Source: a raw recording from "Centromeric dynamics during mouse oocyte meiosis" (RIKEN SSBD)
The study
Confocal time-lapses of mouse oocytes in meiosis, on SUMO, PIAS ligases, Sgo2 and PP2A at centromeres, and on centromeric cohesion.

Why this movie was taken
It is one of a set of raw recordings of oocytes expressing either mEGFP-PIAS1 or, as here, mEGFP-PIAS1(dn), the dominant-negative C350S form of this SUMO ligase. It was not chosen for what it shows and may be uneventful. Left panel: fluorescence, maximum projection of 10 planes 2.7 µm apart; green is the PIAS1(dn) fusion, magenta is H2B-mCherry (chromosomes). Right panel: transmitted light, middle plane only. Field 30 µm, 0.094 µm per pixel; 104 frames about 9.46 min apart, 0 to 973.9 min; 13 missing frames are black. The stage at the first frame is not recorded. Whole-field jumps are probably re-centring. Images are smoothed, gamma 0.8, with one fixed contrast per channel for this movie alone, so a weak channel can show mostly background and brightness cannot be compared between movies. Bleaching is uncorrected. Projection hides depth, and events shorter than the frame interval can be missed.

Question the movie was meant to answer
Not stated; probably, where is the mutant PIAS1 fusion over time, and how do the chromosomes behave in an oocyte expressing it?

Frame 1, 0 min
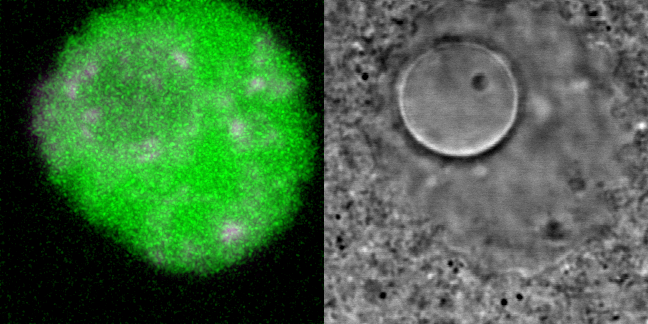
This is a fully enclosed mouse oocyte nucleus, the germinal vesicle, so the cell is still in prophase I. In such oocytes, high cAMP normally holds CDK1 inactive. Once CDK1 activates, the envelope breaks down, homologous pairs condense onto a spindle, and separase cuts arm cohesin at anaphase I, while Sgo2 and PP2A protect the centromeric cohesin that holds sister chromatids together until meiosis II. PIAS1 helps the E2 enzyme Ubc9 attach SUMO to target proteins. The C350S mutation should disable its catalytic RING-type domain, so the excess mutant probably competes with the native ligase. The recording can show where that mutant goes and whether the chromosomes still progress, though without a control here it cannot assign a cause.

PIAS1(dn) has been imported and retained: it fills the nucleoplasm of a nucleus roughly 26 µm across, while the granular cytoplasm has almost none. It is depleted over the large, round nucleolus, about 11 µm wide; the signal remaining there may be nucleoplasm above and below it in the projection. H2B marks separate clumps, several beside the nucleolus and others toward the nuclear edge, so chromatin is not yet individual condensed bivalents. I see no complete perinucleolar chromatin ring, although the weak H2B signal could hide one.

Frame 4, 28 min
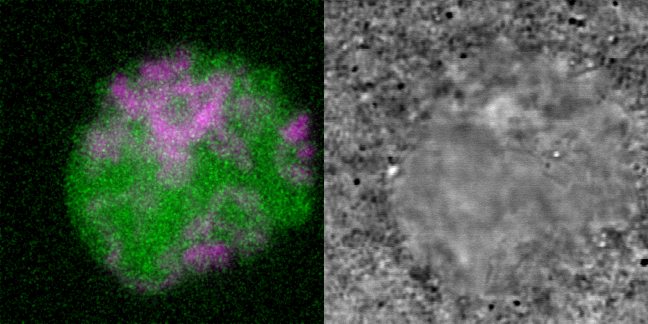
The oocyte is resuming meiosis: its nucleus is being dismantled, probably because CDK1 has become active. The nuclear surface is first deeply notched at 19 min, while the nucleolus is still intact. By 28 min the nucleolus is gone from the transmitted-light plane and the smooth nuclear border is ragged. CDK1 normally shuts down ribosomal RNA transcription and disperses nucleolar proteins; a focus shift alone would not explain the simultaneous changes in both labels.

PIAS1(dn) dims sharply in one interval, yet remains concentrated in a nuclear region shrunk to about 23 µm. It is probably leaking through an opening envelope and being diluted in the much larger cytoplasm; bleaching would be too gradual. H2B now marks larger, stronger clumps, including a cluster near the former nucleolus and patches at the edge. Condensation probably contributes, and H2B-mCherry arriving from the cytoplasm might add signal. Individual bivalents cannot yet be resolved, and PIAS1(dn) shows no clear chromosome enrichment.

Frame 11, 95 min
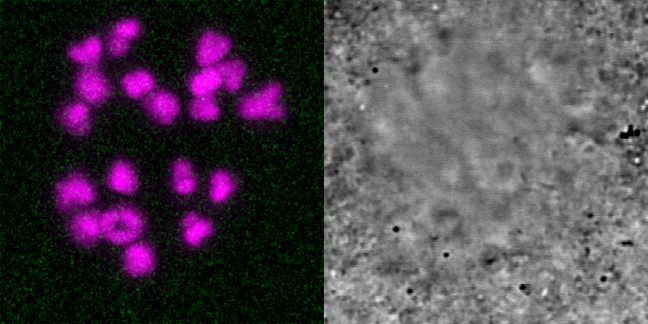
The oocyte has completed nuclear envelope breakdown and entered prometaphase I. PIAS1(dn) falls almost to background between 28 and 38 min, as expected when the remaining nuclear pool escapes into the much larger cytoplasm. It shows no visible retention on chromosomes or centromeres, though a small bound pool could be hidden at this contrast.

The chromosomes condense and gather first, from a ragged network at 38 min into a compact group about 13 by 16 µm, with one dense cluster, by 47 min. That cluster then loosens, and by 95 min roughly 19–20 bodies occupy about 21 by 24 µm, close to the 20 bivalents expected; one is ring-shaped, probably joined by crossovers on both arms. In other mouse oocytes, growing microtubules push bivalents outward onto the surface of a microtubule ball. That probably drives this spreading, and the granule-poor region fits, but microtubules are unlabelled. The gap between upper and lower groups is not anaphase: the bivalents are scattered and no metaphase plate has formed.

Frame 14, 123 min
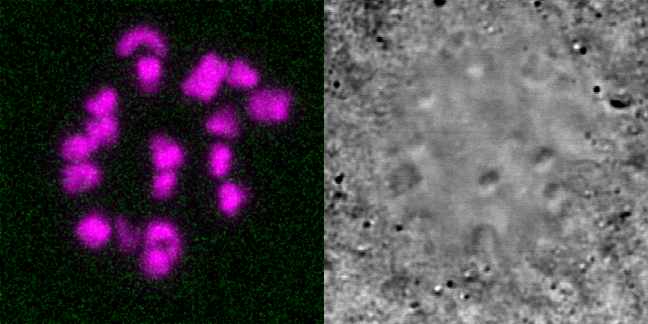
The oocyte remains in prometaphase I and is rearranging its bivalents rather than spreading them further. They still span about 21 by 23 µm, but the empty band between the upper and lower groups fills as individual bivalents shift. That supports reading it as a gap in the scatter, not anaphase. Most now form an irregular ring, with two near its centre. One lower bivalent closes from about 7 to 4 µm from its neighbour between 113 and 123 min while the ring-shaped bivalent barely follows, so this is not just cell drift. Motors and unstable kinetochore attachments probably contribute alongside microtubule pushing.

In other mouse oocytes, bivalents form a belt around the early spindle, which could look like this end-on. However, transmitted light shows a body matching the central pair near the middle plane, so not all bivalents lie on a shell.

The uppermost bivalent bows outward into an arch, perhaps through force on its ends or rotation. The ring-shaped bivalent stays closed, so its homologues remain linked. PIAS1(dn) shows no visible chromosome enrichment.

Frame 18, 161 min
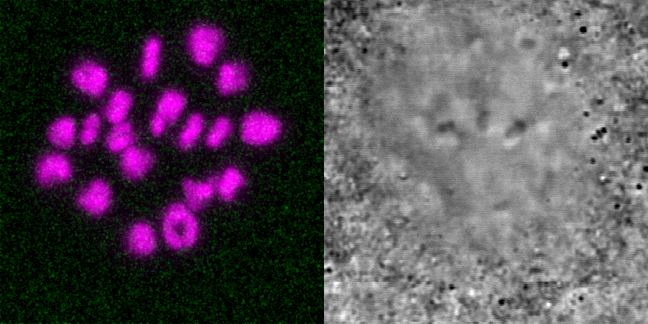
The oocyte is still in prometaphase I, but some bivalents now seem to be coming under organized tension. The bivalents still span about 23 by 22 µm, so net spreading has stalled, yet the ring seen at 123 min has broken up and its interior has filled. About 20 bodies can now be separated, as expected if the homologues remain linked.

Several inner bivalents are slender, with long axes at similar angles, and some lie in a loose row across the group. Upright slender bivalents were already appearing by 142–151 min. This probably reflects early attachment to opposite sides of a developing spindle, but without microtubule or kinetochore labels, biorientation is a guess. Many bivalents remain outlying, so there is no metaphase plate. Transmitted light puts some row members near the middle plane, further weakening the hollow-belt idea.

The ring bivalent turns or stretches to show a clear hole and stays closed, while the arch is lost by 132 min, suggesting a transient bend or rotation. PIAS1(dn) remains near background.

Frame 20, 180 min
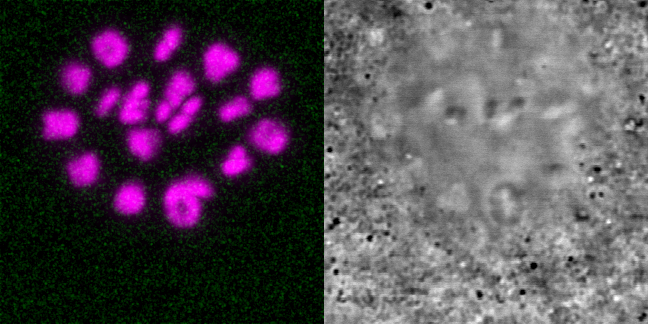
The oocyte remains in prometaphase I, but its bivalents now move more as one array. Most outer bivalents swing about 10–20° in the same sense around the group, and the slender inner ones tilt with them, keeping roughly similar angles. That fits bivalents coupled to a shared microtubule array that is turning, though rotation of the whole oocyte could look the same. The array also shortens along one axis, from about 22 to 19 µm, while its width stays near 23 µm. This may be early gathering, or just a changed view; there is still no metaphase plate.

Outer bivalents again form an irregular ring around the inner row. One inner bivalent shows two lobes joined at a waist, consistent with linked homologues under tension, although kinetochores are unlabelled. A neighbour moves against the ring-shaped bivalent by 170 min and overlaps it at 180, so the hook there is not the ring opening. PIAS1(dn) still shows no chromosome enrichment.

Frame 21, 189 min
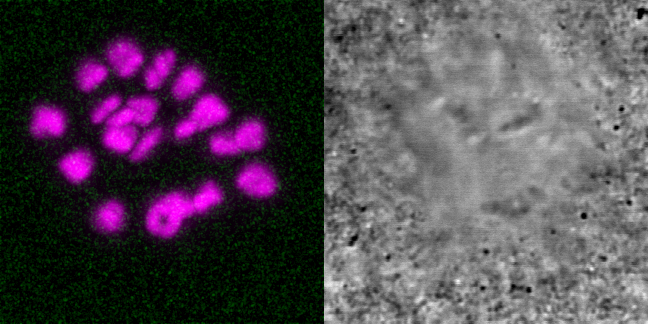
The oocyte is still in prometaphase I, and its bivalents appear to ride a turning array while some reposition within it. The outer bivalents again shift in a common sense, by roughly 10–15° once overall drift is discounted, and the array keeps its span of about 23 by 19 µm. Gathering is therefore no further along. A turning microtubule array or a rolling oocyte would explain this shared part equally well.

Neither alone explains the local changes. Several inner bivalents draw into a tight group, its gap from the lower ones widening from about 5 to 7 µm, while a lower bivalent closes on the ring-shaped one and its neighbour until they touch in projection. Motors and kinetochore attachments being made and lost probably drive this, although tilt could contribute. The slender bivalents still share similar angles but do not form a plate. The ring-shaped bivalent keeps its hole, so its homologues remain linked, and PIAS1(dn) shows no chromosome enrichment.

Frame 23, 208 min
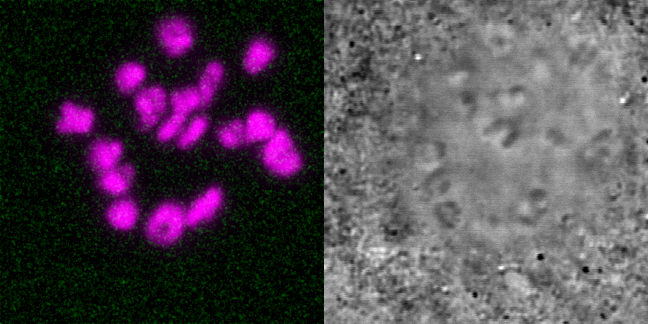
The oocyte remains in prometaphase I, and its bivalents are reshuffling rather than gathering. The array lengthens from about 19 to 21–22 µm while its width stays near 23 µm, so the shortening at 180 min was not lasting compaction. Transmitted light now shows both inner and several outer bivalents near the middle plane, so tilt or a depth shift could explain part of the regained span.

Local change is clearer: the upper arc opens, leaving two bivalents well outside the group, while others close up along one side. Two inner slender bivalents now lie parallel and side by side, with a third elongated one at a similar angle nearby. This probably reflects tension across linked homologues along a developing spindle axis, with other attachments still being made and lost; no plate has formed.

One missing time point makes some identities uncertain, so I cannot confirm further turning. A lower bivalent keeps a small central hole, consistent with the closed ring. PIAS1(dn) shows no chromosome enrichment.

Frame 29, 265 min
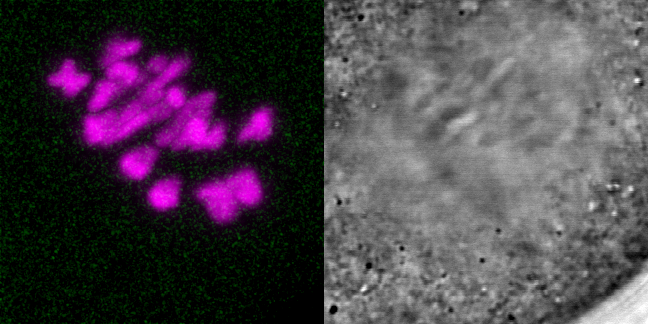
The oocyte is organizing a bipolar spindle: many bivalents now come under aligned tension, although this is still prometaphase I. The inner bivalents are already turning parallel by 227 min and stretch from roughly 3.5–4 µm at 208 min to about 6 µm at 255, forming a side-by-side row across the group. Probably their homologous kinetochores are being pulled toward opposite poles while crossovers and arm cohesin resist. Tilt could add some apparent length, but parallel streaks in transmitted light support the alignment.

Along the direction of the stretched bivalents the array shortens step by step, from about 22 µm at 208 min to 20 at 227, 17 at 236 and 15 at 255, as upper outer bivalents join the row one after another. Gathering is therefore gradual rather than a single move. Several lower and lateral bivalents remain outside, including a cross-shaped one that probably has one crossover, so congression is incomplete. The inner long axes and outer bivalents turn about 25° together, again fitting either spindle or whole-oocyte rotation.

The ring's hole is still visible at 227 min, narrows to a slit by 236, and is then obscured by overlap or turning. PIAS1(dn) shows no chromosome enrichment.

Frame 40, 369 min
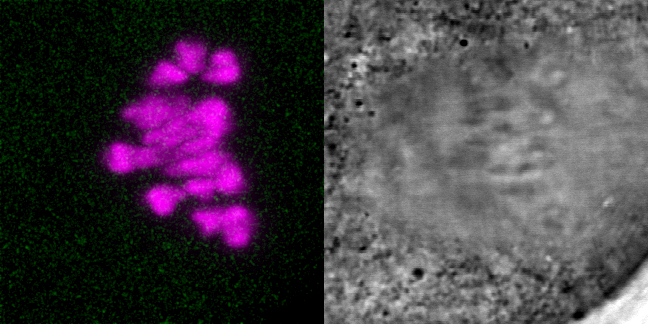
The bipolar spindle persists, but the oocyte is still in prometaphase I, about 5.5 h after envelope breakdown. Inner bivalents stay stretched and parallel, as expected if homologous kinetochores pull toward opposite poles while crossovers hold them together. By 350–369 min the granule-poor cytoplasm is elongated along the same direction, strengthening the case that this is the spindle axis.

Congression is slow and incomplete. The isolated lateral bivalent at 265–303 min appears to join the row by 321, but the array is still about 20 µm long at 369. Outer bivalents remain compact, with some offset toward either pole and three grouped beyond one end of the row. Some probably lack stable biorientation. The long, knobbed body on one side could be a stretched bivalent or two overlapping ones.

The shared axis swings one way by 303 min, back by 331, then forward again by 350, so this is rocking rather than steady turning of the spindle or oocyte. No homologues have separated, and PIAS1(dn) still shows no chromosome enrichment.

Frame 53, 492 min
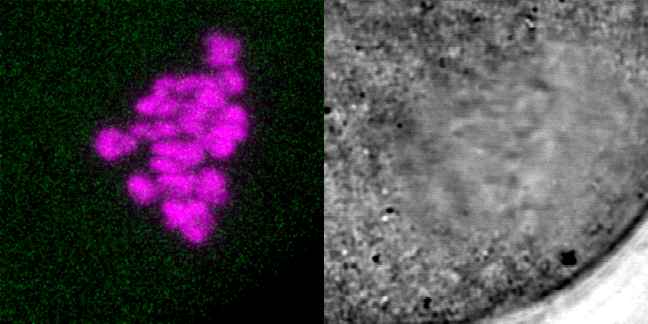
The oocyte is still aligning its bivalents about 7.7 h after envelope breakdown, and homologues have not visibly separated. The group of three beyond one end of the row joins it by 407 min, leaving one bivalent at that tip through 492, so attachments are still being corrected. The array nevertheless stays about 20 by 14 µm: gains at the end are not becoming a tight metaphase plate.

Stretched inner bivalents alternate with compact ones flanking them on both poleward sides. One flanking bivalent still stands out at 473–492 min; probably some lack stable biorientation, although depth overlap hides their connections. The shared axis swings roughly 30° by 473, then partly returns, extending the rocking.

A bottom bivalent shows a faint central hole at 407–435 min, consistent with the closed ring. PIAS1(dn) shows no chromosome enrichment, but its cytoplasmic signal rises about 1.7-fold between 369 and 492 min, against any bleaching. The oocyte is probably still making the fusion from its injected message, although changing depth or autofluorescence could contribute. The new protein stays diffuse and, if anything, is slightly weaker over the bivalents. Other mouse oocytes often take 8–10 h to reach anaphase I, so this is not yet evidence of arrest.

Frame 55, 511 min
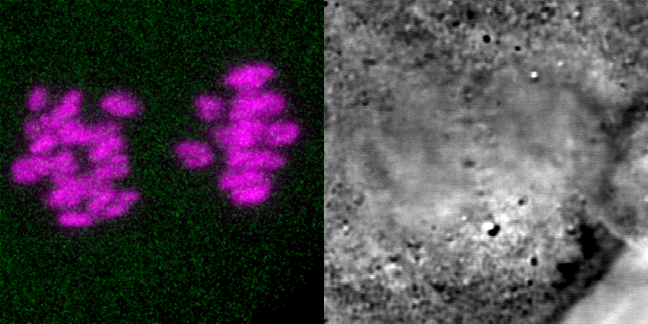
The oocyte has entered anaphase I, about 8 h after envelope breakdown, and its homologues have separated. Within 19 min the single 492 min array becomes two sets whose main masses lie roughly 16 µm apart, along the axis of the stretched bivalents. That supports biorientation for most of them. The anaphase-promoting complex has probably destroyed securin and cyclin B, freeing separase to cut arm cohesin; Sgo2–PP2A should still protect centromeric cohesin, so each set probably contains paired sisters.

No tight plate is seen at 492 min. Mouse oocytes can tolerate some misaligned bivalents at anaphase onset, which may explain this. Two bodies trail the set nearer the cortex and one trails the other set, without a visible bridge. The innermost has a paler middle, perhaps two sister chromatids side by side, though an unseparated bivalent cannot be excluded.

The cortex beside the nearer set is now deeply indented, with a rounded lobe, possibly early polar body formation. PIAS1(dn) shows no chromosome enrichment, and its expression has not blocked anaphase I.

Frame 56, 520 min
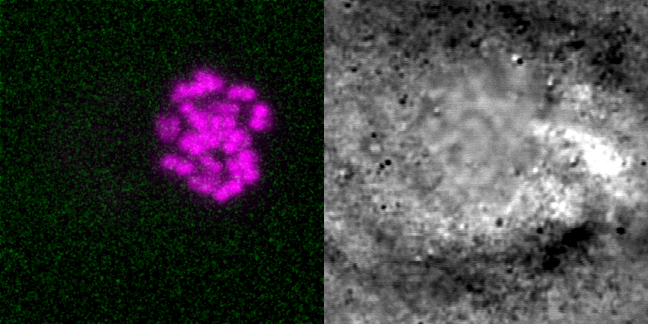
Anaphase I has not reversed: one separated chromosome set is in view, and the other has probably left the imaged volume. A 9 min interval is ample for an oocyte to turn or be re-centred as it divides, and the cortical indentation is also gone. A faint H2B haze to one side may be the other set beyond the stack. I cannot tell which set remains, and overlap of both along the depth axis is not fully excluded.

The visible group, about 11 by 12 µm, is a rounded cluster of roughly 20 condensed bodies in granule-poor cytoplasm, perhaps a set seen more nearly face-on. Some bodies are two-lobed, consistent with sisters still joined at centromeres, though neighbours could overlap. One paler, rounded body lies at the edge, possibly the earlier laggard. Polar body extrusion cannot be judged here. PIAS1(dn) shows no chromosome enrichment.

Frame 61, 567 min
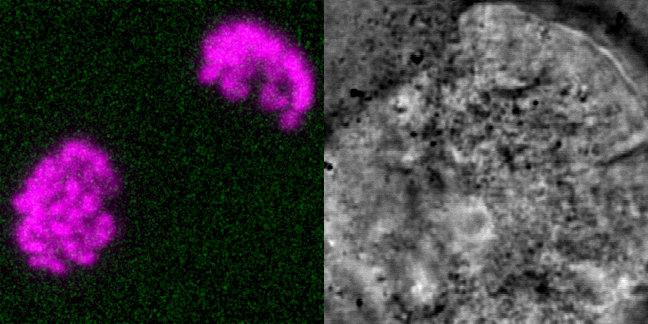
The oocyte is carrying one separated set of homologues toward its surface and appears to be forming the first polar body. At 567 min both sets are in view, about 22 µm apart compared with 16 µm at 511, with no H2B bridge or laggard left between them. This confirms two-way segregation, and a return of the second set through turning or re-centring best explains its absence at 520–548.

One set curves as a crescent beneath a dome of cortex about 20 µm wide, notched at both edges, with short processes facing the other set, probably trailing chromosome arms. In other mouse oocytes, anaphase spindle elongation and an actomyosin ring drive this asymmetric extrusion. No complete septum is visible, so cytokinesis is not shown to be finished.

The inner set does not shrink between 520 and 548, its outline staying about 10 by 12 µm, but the gaps between its chromosomes close and its paler edge body merges in. H2B fills about 78% of the outline at first and 92% at 548–567. The chromosomes are probably clustering, though a changed view could add to it; the set stays lumpy, with no sign of a nucleus re-forming. PIAS1(dn) is slightly weaker over this packed set than in the cytoplasm around it, so the mutant is not being recruited to chromosomes.

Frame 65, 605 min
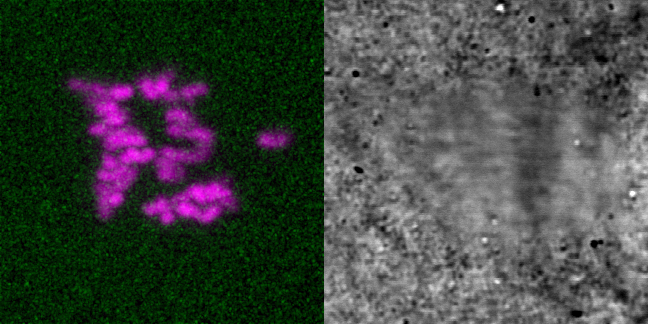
The oocyte is passing directly into meiosis II without re-forming a nucleus: CDK1 is probably rising again, and a new spindle is pulling the retained chromosomes apart from one another. The inner set starts loosening at 577 min, resolves into individual bodies by 586, and spreads fastest through 596. One body then has two arms diverging from a bright end, as expected for a dyad with sister centromeres joined and arm cohesin gone, although two chromosomes could overlap.

By 605 min many chromosomes form a ragged row about 13 µm long, across parallel streaks in granule-poor cytoplasm that probably mark spindle fibres. The row lies toward one side, other bodies are scattered, and one sits about 4 µm beyond them, so this looks like prometaphase II rather than an aligned plate.

The polar body rounds up at 577, and a continuous border separates it from the oocyte at 586. Cytokinesis is probably nearly complete, but the set inside leaves view as the field shifts. Cytoplasmic PIAS1(dn) keeps rising, to about 1.7 times its 492 min level by 605, probably through continued synthesis with some effect of changing depth. Even so, it shows no chromosome enrichment.

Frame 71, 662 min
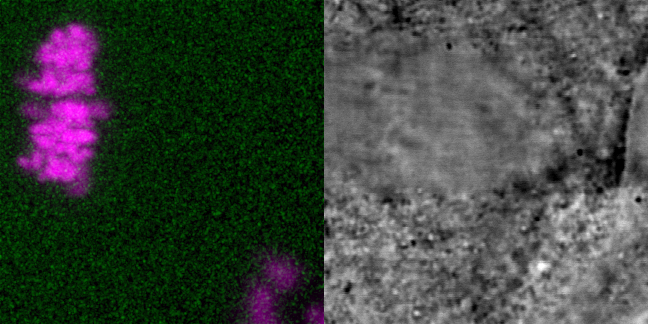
The oocyte has congressed its retained chromosomes into a metaphase II plate. Measured along the spindle axis, the array is about 18 µm at 615 min, with chromosomes already lying parallel, then shrinks to about 11 µm by 634 and 8–9 µm by 662, while staying about 15 µm across. The last two laggards on one side join between 624 and 634, the fastest phase. Sister kinetochores have probably become bioriented, with remaining centromeric cohesin resisting the pull. The plate crosses the granule-poor spindle region, and arms still protrude poleward. Unlike meiosis I, where no tight plate was seen, alignment takes about an hour from first loosening. Metaphase II arrest normally follows, but cannot yet be judged.

The polar body's H2B re-enters view at the field edge at 615 min, as a dim mass with a tail that still reaches that edge at 624. By 634 the field has shifted about 5 µm and two masses about 11 µm apart are visible. Measured from the plate, the second one would have lain outside the field at 624. The polar body's chromosomes are therefore spread out, but nothing shows them splitting within this interval. PIAS1(dn) shows no chromosome enrichment and does not prevent alignment.

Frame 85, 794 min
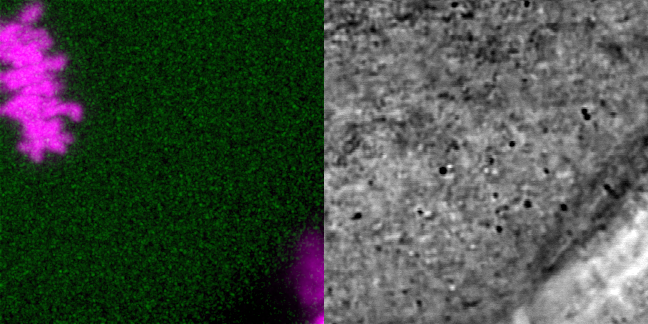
The oocyte now appears to be holding at metaphase II. Its chromosomes have stayed in a plate for about 160 min since 634 min, and no sister sets separate. In other mouse oocytes, Emi2 keeps the anaphase-promoting complex inhibited until fertilization, so separase stays inactive and centromeric cohesin survives. That probably applies here, although neither is labelled.

The plate is not static. It remains about 14–16 µm long, but tilts about 20° one way by 681–728 min, returns by 747 and leans slightly the other way by 794, from spindle or whole-oocyte rocking. One chromosome arm projects poleward at 709–728 and is less prominent by 747, as expected of mobile arms around bioriented centromeres. At 794 the field edge clips the plate. The granule-poor spindle region leaves the middle plane, probably through depth shift or rotation rather than spindle loss, since alignment persists.

The polar body's H2B remains in soft masses, too near the field edge to judge their fate. PIAS1(dn) is now clearly brighter in the cytoplasm than beyond the cortex, at about twice its 492 min level, and is still creeping up. It nevertheless shows no enrichment on the plate.

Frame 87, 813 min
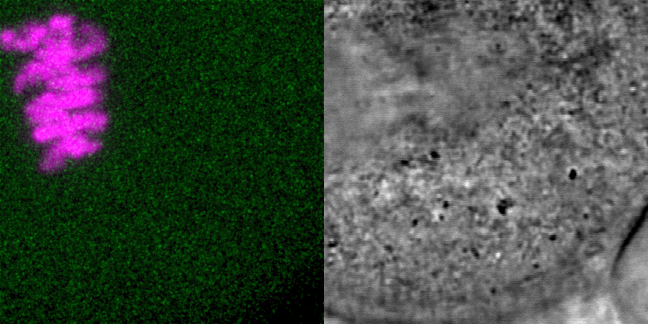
The oocyte is still holding at metaphase II, about 3 h after the plate formed, and its sister chromatids have not separated into two sets. The plate is again almost wholly in view, about 15 µm long and mostly 7–8 µm along the spindle axis. Several chromosomes now resolve as slender bodies lying side by side, with arms protruding toward both poles. This probably reflects a changed view of a bioriented plate rather than stretching toward anaphase. One arm at the plate's end reaches farther poleward, to the field edge, but there is no matching movement on the other side.

The granule-poor spindle region returns around the plate, with faint streaks running across it. That supports the earlier reading that the spindle had left the middle plane rather than disassembled. The polar body's H2B has left view, so its fate remains unknown. PIAS1(dn) stays faintly cytoplasmic, with no visible chromosome enrichment.

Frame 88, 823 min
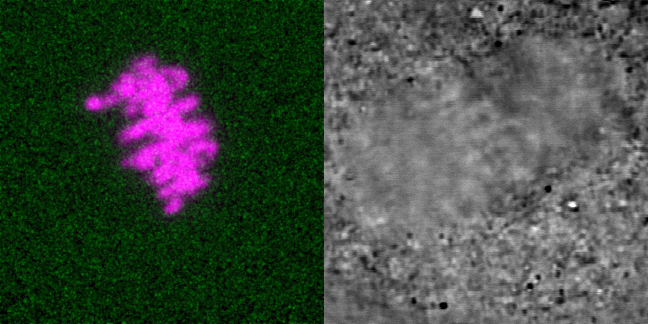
The oocyte is still holding at metaphase II, with its chromosomes near the middle of an intact spindle region and no split into two sister sets. Re-centring now shows the whole plate, still about 15 µm long and mostly about 7 µm along the spindle axis. The granule-poor zone extends roughly 26 µm along that axis, with the plate near its midpoint, as expected if opposing pulls on sister kinetochores balance. Plate and arms have tilted together by about 15°, which fits more spindle or whole-oocyte rocking.

The long projection, clipped at 813 min, reaches about 3 µm beyond its neighbours as a thin stalk with a bright knob. It may be a chromosome arm turned toward the viewer at its tip. Alternatively, the knob could be dense pericentromeric chromatin on a chromosome or chromatid displaced poleward. Without a centromere marker, and with no matching body opposite, lost cohesion cannot be inferred. PIAS1(dn) shows no chromosome enrichment.

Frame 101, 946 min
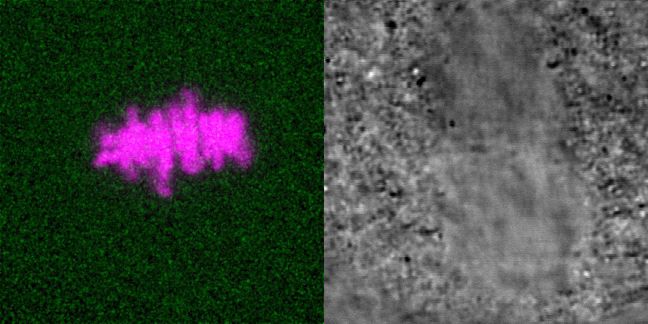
The oocyte remains in metaphase II, about 5 h after the plate formed, and sister chromatids have not separated into two sets. The strengthened reading is a stable arrest, probably because Emi2 still restrains the anaphase-promoting complex.

The plate and granule-poor spindle region turn together by about 75°, unevenly: the spindle axis turns only about 13° by 860 min and about 60° between then and 946, while the plate briefly swings back at 851. The net turn goes one way and is much larger than the earlier rocking. A smooth border near one pole seems to move with them, which favours rotation of the whole oocyte, though the spindle could be turning within it.

The plate stays about 15 µm long, but its main body becomes more even, about 6 µm along the spindle axis at 946 min. Better edge-on viewing may contribute. The knobbed projection is gone by 842 min and others come and go, favouring mobile arms over a chromosome or chromatid lastingly displaced poleward. Parallel slender chromosomes suggest that biorientation persists. Cytoplasmic PIAS1(dn) has levelled off and still shows no chromosome enrichment.

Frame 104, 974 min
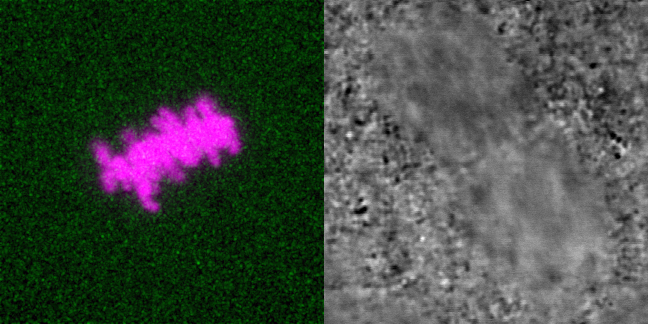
The oocyte is still holding at metaphase II as the recording ends, about 5.7 h after the plate formed, with no sign of its sister chromatids separating into two sets. Plate and granule-poor spindle region tilt together by about 15–25°, mostly between 955 and 964 min, so the chromosomes stay across the spindle as it turns. That fits intact, opposed kinetochore attachments; spindle and whole-oocyte rotation cannot be told apart here.

The plate remains about 14 µm long. One arm reaching poleward at 946 min is joined by a second at 955; at 964 only a blunt, dimmer projection remains, and at 974 a hooked one protrudes. Such turnover favours mobile arms and changing view over lost cohesion.

PIAS1(dn) still shows no chromosome enrichment. Its expression did not prevent anaphase I, apparent polar body formation or sustained MII alignment, but without a control or centromere marker, subtler effects on SUMO or cohesion remain untested.

